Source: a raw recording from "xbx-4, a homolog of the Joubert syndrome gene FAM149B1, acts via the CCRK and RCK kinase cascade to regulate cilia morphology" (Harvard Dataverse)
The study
The authors film GFP-tagged XBX-4, the worm homolog of the Joubert syndrome protein FAM149B1, in sensory cilia of live C. elegans, wild type or mutant for dyf-18 (the CCRK kinase), and make kymographs and particle velocity measurements.

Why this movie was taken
It is one of several wild-type amphid recordings, collected for comparison with dyf-18 mutants and with other cilia. All deposited recordings are included, also those filed as not moving or discarded, so movement should not be assumed. It shows a live head; grey is XBX-4::GFP, expressed from the xbx-4 promoter (promoter and tag order inferred from the file name). Dendrites and autofluorescence may also appear. Single plane, one channel (488 nm), 512 x 512 px, 0.133 µm per pixel; 134 frames, 0.301 s apart, 0 to 40.0 s. No stimulus is recorded; age, immobilisation and orientation are unknown. Frames are lightly smoothed, with fixed contrast and gamma 0.5 (brightest spots may clip) and no bleach correction. The stack was probably motion-aligned, so shifting black edges and whole-image jumps or rotations can be artefacts.

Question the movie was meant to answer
Where is XBX-4::GFP in wild-type amphid cilia, and do any particles of it move along them and, if so, how fast?

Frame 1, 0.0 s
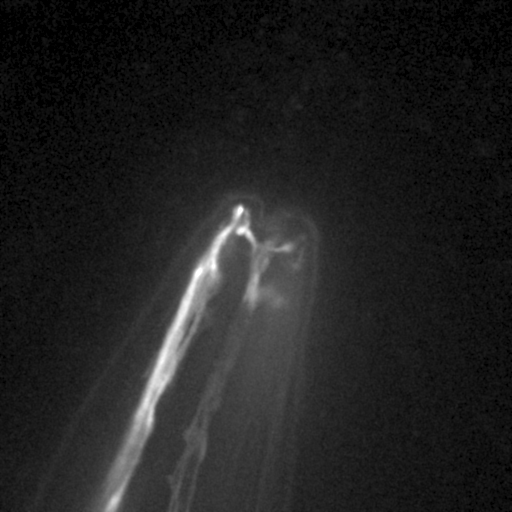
The amphids are the worm's paired main chemosensory organs. In each, twelve neurons send dendrites to the nose, where they end in cilia: some run in a narrow bundle through a glial channel to the outside, while wing-type and finger-like endings stay embedded in glia. In other work, kinesin-II and OSM-3 carry intraflagellar transport (IFT) trains outward at roughly 0.5-1.3 µm/s and dynein returns them. CCRK-family kinases such as DYF-18 help regulate this traffic, and human FAM149B1 is linked to ciliary disease. The experiment asks whether XBX-4 sits still, diffuses, or travels in cilia like IFT cargo.

In this head, XBX-4::GFP fills one sensory bundle strongly, running back from the nose tip for over 40 µm. Amphid channel cilia are only about 7-8 µm long, so most of this length is probably dendrite, meaning XBX-4 is not confined to cilia. Near the tip, thin converging processes and bright spots probably mark cilia and their bases, though labial or cephalic endings could contribute. A second bundle is fainter, probably the opposite amphid lying out of focus. The overlapping processes blend into nearly continuous signal, and one frame cannot distinguish moving particles from fixed accumulations.

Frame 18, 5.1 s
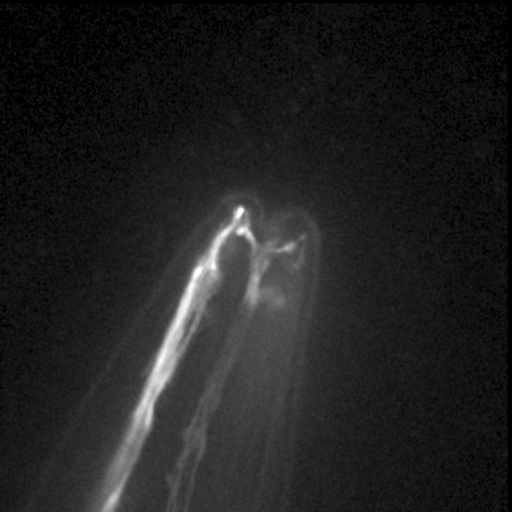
XBX-4::GFP keeps essentially the same distribution over these five seconds, so most of the visible protein sits in stable pools. The strongest spots at the nose tip and at the shoulder where the main bundle narrows hold their places relative to the surrounding processes. That shoulder lies about 8-10 µm behind the tip, close to amphid channel cilium length, so it probably marks the ciliary bases, with cilia ahead and dendrites behind. Strong signal on both sides would mean that XBX-4 enters cilia while a large share stays in dendrites.

IFT at 0.5-1.3 µm/s would cover roughly 2.5-6.5 µm in this time, so the persistent spots are not single travelling trains. No particle can be followed along the narrow segment, but dim trains could be hidden by the dense, overlapping signal. The bundles' slight sideways shift farther back, and the varying reach of the short side process near the nose, are better explained by head tilt, focus or alignment than by transport or growth.

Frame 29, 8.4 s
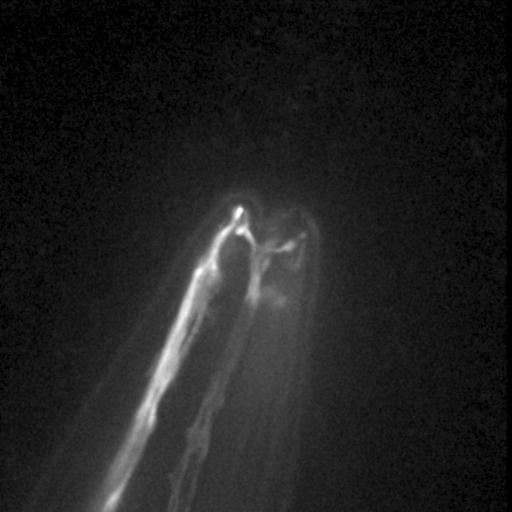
XBX-4::GFP again keeps its distribution over these 3.3 s. The spots at the nose tip and at the main bundle's shoulder stay put, although a train moving at IFT speeds would have advanced about 1.5-4 µm. This strengthens the case for stable pools, but does not exclude dim trains or rapid exchange of single molecules. Along the main narrow segment there is a hint of faint tipward drift at about 0.4 µm/s, too weak in one short interval to count as transport.

The second bundle helps with the anatomy. Its narrow front part is well labelled and ends in a shoulder about 11 µm behind the shared tip spot (roughly 12 µm along the process), a little deeper than the main bundle's 8-10 µm. Amphid transition zones, at the ciliary bases, are staggered between cells from about 9 to 13 µm behind the nose (PMC3965213), so both shoulders can still be read as ciliary bases of the paired amphids. Behind the second shoulder the signal drops sharply, so XBX-4 may be denser in cilia than in dendrites there, though dendrites leaving the focal plane would look similar. The dendrites of both bundles shift sideways together by up to half a micrometre, keeping their shape, as expected from slight head movement or alignment rather than transport.

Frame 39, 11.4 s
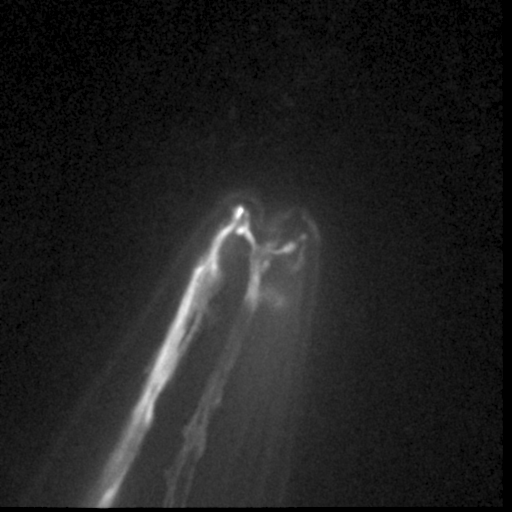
XBX-4::GFP remains in steady pools for another 3 s, now most informatively in the dendrites. About 20 µm behind each bundle's ciliary-base shoulder, the main bundle keeps a bright kink and the fainter one a knot where its strands meet. Neither slides along its bundle, although cargo moving at about 1 µm/s would have travelled some 3 µm. They are therefore probably fixed swellings or places where dendrites cross and their signals add, rather than transport packets.

Between these landmarks, individual strands carry fairly smooth signal, which suits XBX-4 spread through the dendritic cytoplasm or along its membrane; sparse dim carriers could be lost in it. The rear dendrites swing sideways together by roughly half a micrometre while the nose stays put, as expected from head movement left over after alignment.

The tip and shoulder spots hold their places, but in the main bundle's narrow segment between them faint brightenings now seem to run toward the tip at roughly 0.7-1 µm/s. That is the direction and speed expected of anterograde IFT, on top of a much larger pool that does not move. Each is so dim beside the pool that this stretch alone makes transport probable, not certain, especially while the head is swinging.

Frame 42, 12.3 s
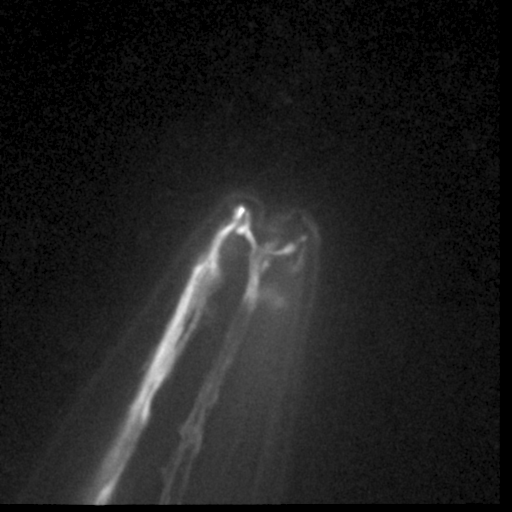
XBX-4::GFP shows no detectable redistribution over this 0.9 s. The spots at the nose tip and the ciliary-base shoulders keep their places, and the thin strand running beside the main bundle just behind its shoulder, probably one or a few separate dendrites, stays continuously labelled. This interval is a weak test of transport: at 0.5-1.3 µm/s a train would advance only about 0.5-1.2 µm, easily lost among overlapping processes.

What does move is the tissue, or the alignment of it. The kink in the main bundle and the knot in the fainter one swing the same way by about half a micrometre, while the nose hardly shifts. Two bundles pivoting together, with their landmarks keeping their spacing from the shoulders, fits slight head rotation or residual alignment error, not cargo sliding along dendrites. The kink and knot therefore still look like fixed features of the dendrites.

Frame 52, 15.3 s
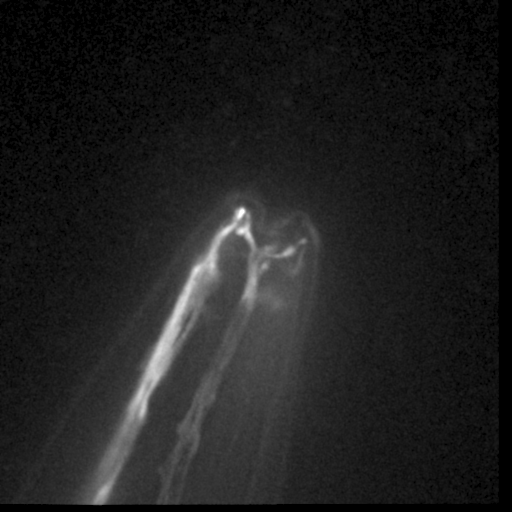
XBX-4::GFP stays in the same pools over these 3 s, with no packet that can be followed along a cilium or dendrite. The spots at the nose tip and both ciliary-base shoulders persist, although cargo at 0.5-1.3 µm/s would have covered 1.5-3.9 µm; the faint tipward brightenings suspected earlier are not detectable in this stretch on its own. The dendritic kink and knot finish their sideways swing with another 0.3 µm, together and without sliding along their bundles. They now lie about 1.3 µm from where they were at 8.4 s, so a slow roll of the head or imperfect alignment still explains the shift.

The short side process near the nose keeps its row of bright swellings while its outer end brightens by about a quarter, along with the small spot beside the fainter bundle. Endings on one side of the nose sharpening together suits a small roll into focus better than transport. The process may be an embedded amphid ending or another sensory ending.

One caution about the anatomy: the paired amphid pores lie on opposite sides of the mouth, yet these bundles appear to converge on one tip. An oblique view could produce this, but the second bundle's identity as the opposite amphid should remain provisional.

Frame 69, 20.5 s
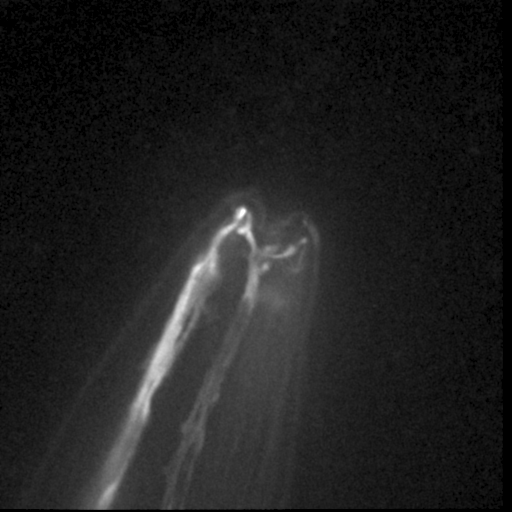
XBX-4::GFP keeps its pools through another 5.2 s. This is a stronger test than the shorter intervals, because a train at 0.5-1.3 µm/s would cover 2.6-6.8 µm, approaching a channel cilium's full length. The tip spots and both ciliary-base shoulders nevertheless stay in place.

A freely diffusing protein would normally even out over a few micrometres within seconds, so the lasting bright spots probably reflect bound XBX-4, locally larger volume or several overlapping endings. Some XBX-4 probably does pass through the main narrow segment: faint brightenings drift tipward again, slowly, at about 0.3-0.7 µm/s. In phasmid cilia, single kinesin-II motors start at about 0.1 µm/s and reach only 0.35 µm/s across the transition zone (PMC11043347), so slow movement near the base would not be surprising. These brightenings are too dim to trace one by one here.

The dendrites swing back, the kink by about 0.4 µm and the knot by about 0.7 µm relative to the nose. The same direction but unequal size suggests a roll or slight bend of the head, or residual alignment error, rather than cargo. In the side process near the nose, the inner swelling dims by about a seventh while the outer one does not, and their order is kept, suggesting a small tilt rather than cargo leaving; some bleaching is possible.

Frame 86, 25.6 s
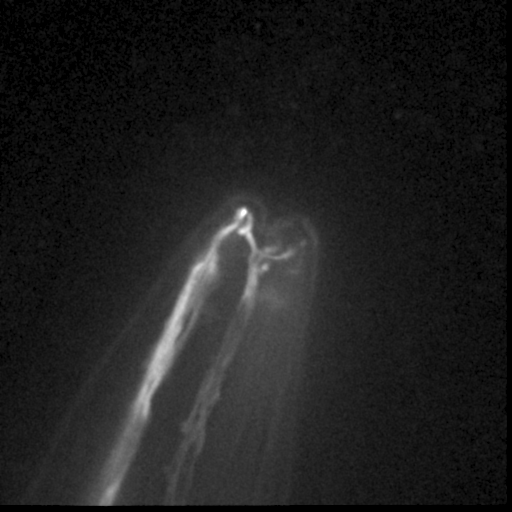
XBX-4::GFP stays in its fixed pools for another 5.1 s, and the position test is cleaner because the head hardly swings. The dendritic kink and knot return to almost the same positions, within a few tenths of a micrometre, while cargo at 0.5-1.3 µm/s would have covered 2.6-6.6 µm. This supports the earlier reading that their sideways shifts were head movement or alignment, and that they are fixed features of the dendrites. No tipward movement is detectable in the main narrow segment in this stretch.

The tip spots, both ciliary-base shoulders and the small separate spot beside the fainter bundle's narrow segment also hold their places. That last spot is probably the base or swelling of another sensory ending.

Brightness does change. The main kink and the outer spot of the main shoulder lose about a fifth to a quarter of their signal, while the separate spot and the fainter bundle's dendrites do not. The side process fades too: its inner swelling dims through the interval, and its outer end starts to fade at about 24 s and has lost nearly half its signal by 25.6 s. Neighbouring faint structures at the head's edge soften with it. Endings on both sides of the nose fading while others hold is better explained by a slight tilt out of focus than by XBX-4 leaving or by bleaching alone.

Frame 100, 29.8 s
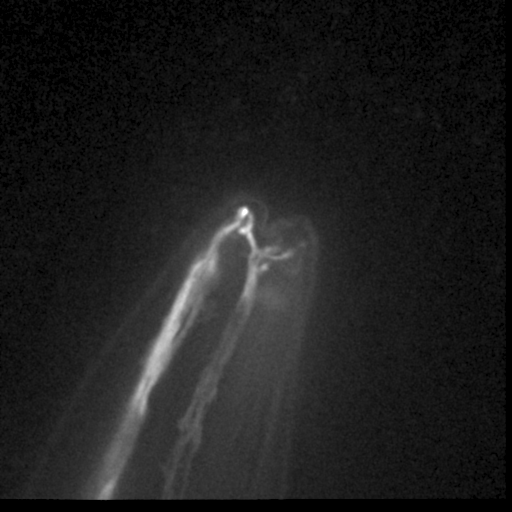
XBX-4::GFP remains in the same pools over these 4.2 s, and the dendrites show most clearly that these are fixed. The main bundle's kink and the fainter bundle's knot swing together by about half a micrometre, yet the kink stays roughly 29 µm from the nose tip, within a few tenths of a micrometre. A pivot that preserves this distance fits head rotation or leftover alignment error. Cargo at 0.5-1.3 µm/s would have moved 2.1-5.5 µm along the dendrite.

The tip spots and both ciliary-base shoulders also hold, so those pools are probably anchored or reflect local volume or overlap. No train can be followed between them, although faint ones could be hidden.

The small spot beside the fainter bundle becomes less round and more drawn out toward it, while the outer end of the side process fades further. Both sit on the same side of the nose, so a slight tilt or focus change is likelier than XBX-4 moving; bleaching may add to the fading.

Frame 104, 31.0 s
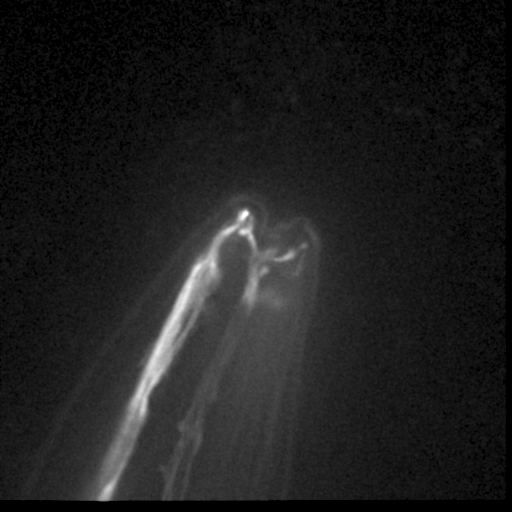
The head appears to roll or shift slightly through the focal plane, changing which endings are sharp while XBX-4::GFP itself probably stays where it is. Over 1.2 s, the fainter bundle's dendrites dim progressively along some 15 µm behind their shoulder, while the outer end of the side process, the nearby head edge and the main bundle's strands sharpen. Protein leaving by transport at 0.5-1.3 µm/s would cover only 0.6-1.6 µm, too little to empty such a length.

The side process's recovery also shows that its earlier fading was mostly defocus, not bleaching or loss of XBX-4. The dimming dendrites likewise weaken the earlier suggestion that XBX-4 is denser in cilia than in dendrites of that bundle, since focus alone can deepen the drop at the shoulder.

The tip spots, shoulders and main bundle's kink persist, and no train can be followed, though this interval is too short and defocused to exclude one.

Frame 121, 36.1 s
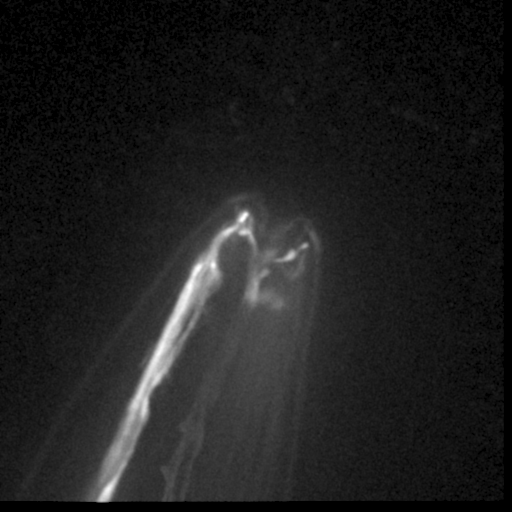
The head has probably settled at a slightly different focal depth, while XBX-4::GFP keeps its stable pools. Most of the change comes within the first second: the fainter bundle's dendrites dim further, while the main shoulder, the side process and the curved, hazy ending beside the fainter bundle's shoulder become clearer, and this state then largely holds to 36.1 s. Different endings gaining and losing sharpness together fits a roll through focus, not XBX-4 passing between them. The main kink and the shoulder's outer spot, which had faded by more than a third since the first ten seconds, are now at least as bright as at the start, so that fading was mostly focus rather than lost protein.

The new plane helps with the anatomy. The main shoulder again shows the distinct inner spot it had at the start, about 2 µm from its outer edge and 7-8 µm behind the nose-tip spot. Amphid transition zones are staggered over about 3 µm from cell to cell (PMC3965213), so the shoulder probably contains several ciliary bases. The "separate spot" beside the fainter bundle now reads better as part of a short slanting process reaching that bundle than as an isolated base.

Cargo at 0.5-1.3 µm/s would have covered 2.6-6.6 µm, yet the shoulders, side-process swellings and dendritic kink hold. The nose-tip spot draws out into a short oblique streak, its brightest point shifting back by about half a micrometre with the focal change. No directed transport is detectable in this stretch, though dim trains could be hidden.

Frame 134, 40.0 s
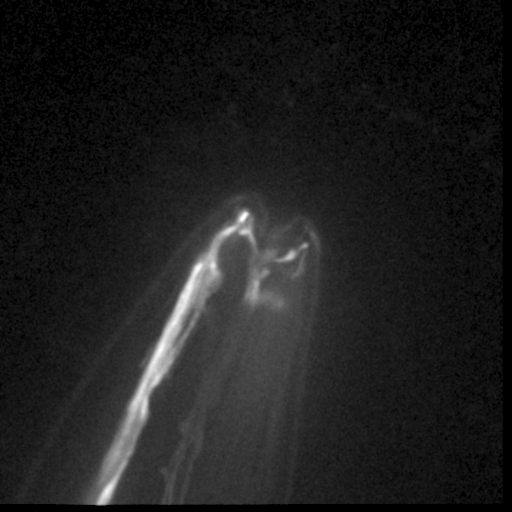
XBX-4::GFP ends the recording in the same stable pools. Over these 3.9 s the head barely shifts, so this is one of the cleaner tests: cargo at 0.5-1.3 µm/s would have covered about 2-5 µm, yet the tip spots, both spots at the main ciliary-base shoulder, and the dendritic kink about 29 µm behind the nose stay within a few tenths of a micrometre. The fainter bundle's dendrites remain dim but keep their knot, which fits the new focal depth persisting rather than XBX-4 continuing to leave. Slight dimming of the side process without movement of its swellings could be focus or bleaching.

Across 40 s, XBX-4 occupies the probable cilia, their bases and long stretches of dendrite, mostly in pools that are anchored or reflect local volume and overlap. A small part probably moves. Over the first 24 s, faint brightenings in the main bundle's narrow segment shift toward the tip, at about 0.3 µm/s near the ciliary bases and about 0.8 µm/s farther out, within the range of anterograde IFT; tissue beside the bundle shows no such tipward movement. They are too dim to trace singly, no return movement is detected, and neither this last stretch, the fainter bundle nor the dendrites show any, so these speeds are estimates for the population rather than measured tracks.

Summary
The amphid neurons carry dendrites to the nose, where their cilia sense chemicals. Over 40 s, XBX-4::GFP occupied the probable cilia, their bases at a shoulder about 8-10 µm behind the tip, and more than 20 µm of dendrite in the main bundle. A fainter second bundle, provisionally the opposite amphid, has its shoulder about 11 µm back. Both depths fit the staggered amphid transition zones, about 9-13 µm behind the nose (PMC3965213).

The pools at the tip, shoulders and dendritic kink persisted throughout. The kink stayed about 28-30 µm from the nose, although cargo at published IFT speeds (0.5-1.3 µm/s) would travel 20-50 µm in that time. Most XBX-4 is therefore probably bound, or the pools reflect local volume and overlapping processes.

A much smaller part appears to move. In the main bundle's narrow segment, faint brightenings shifted toward the tip during the first 24 s.

The large visible motion belongs to the head or the alignment. Dendrites swung sideways together by about 1.3 µm between 9 and 15 s, then partly back. The main shoulder and kink lost a third to half of their brightness by 29.8 s and regained it by 32 s, while the fainter bundle's dendrites dimmed, as expected from a roll through focus.

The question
Location is fairly clear: XBX-4::GFP is in probable amphid cilia, at their bases and in dendrites (0.0, 11.4 and 20.5 s), although no second marker confirms boundaries or cell identities. Movement is probable but faint. Kymographs along the main narrow segment, corrected for head motion, show tipward movement at about 0.3 µm/s near the bases, 0.6 µm/s in the middle and 0.8 µm/s farther out (0-24 s). It was absent in tissue beside the bundle, and was not detected in the last 8 s. Another recording, apparently of the same head (Amphid-wt_137), shows clearer tipward streaks at about 0.3-0.9 µm/s. Moving particles carry well under 5% of the local signal: test particles of 5%, added every 2.5 s, gave a much stronger result. Single tracks could not be measured, so these are population estimates. No return movement was detected, nor any movement in the fainter bundle or the dendrites.

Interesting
1. The tipward speed seems to rise from base to tip. In amphid cilia, kinesin-II and OSM-3 share the middle segment and faster OSM-3 alone enters the distal one (PMC3555962), so XBX-4 could ride the same trains. Overlapping cilia with staggered bases could also mix speeds. Confidence in tipward movement is moderate to high, in the speed change low to moderate. Two-colour imaging with an IFT protein in single neurons would test it.

2. XBX-4 forms a lasting bright spot at the nose tip. It could accumulate at ciliary tips, or several endings may simply converge there. Confidence in persistence is high, in tip enrichment low. Single-neuron expression with a ciliary membrane marker, plus photobleaching, would separate local volume, binding and exchange.

3. A short side process, about 6-7 µm long, carries swellings that keep their order as focus changes (clear at 20.5 and 40.0 s). In the other recording it looks like part of a branched ending leaving the fainter bundle. AWA wing cilia branch into neighbouring lips (PMC3965213) and change strongly without XBX-4 (PMC13126320), so it may be a wing ending, though labial or cephalic endings remain possible. Confidence is moderate for fixed swellings, low for identity. Cell-specific markers and z-stacks would test this.

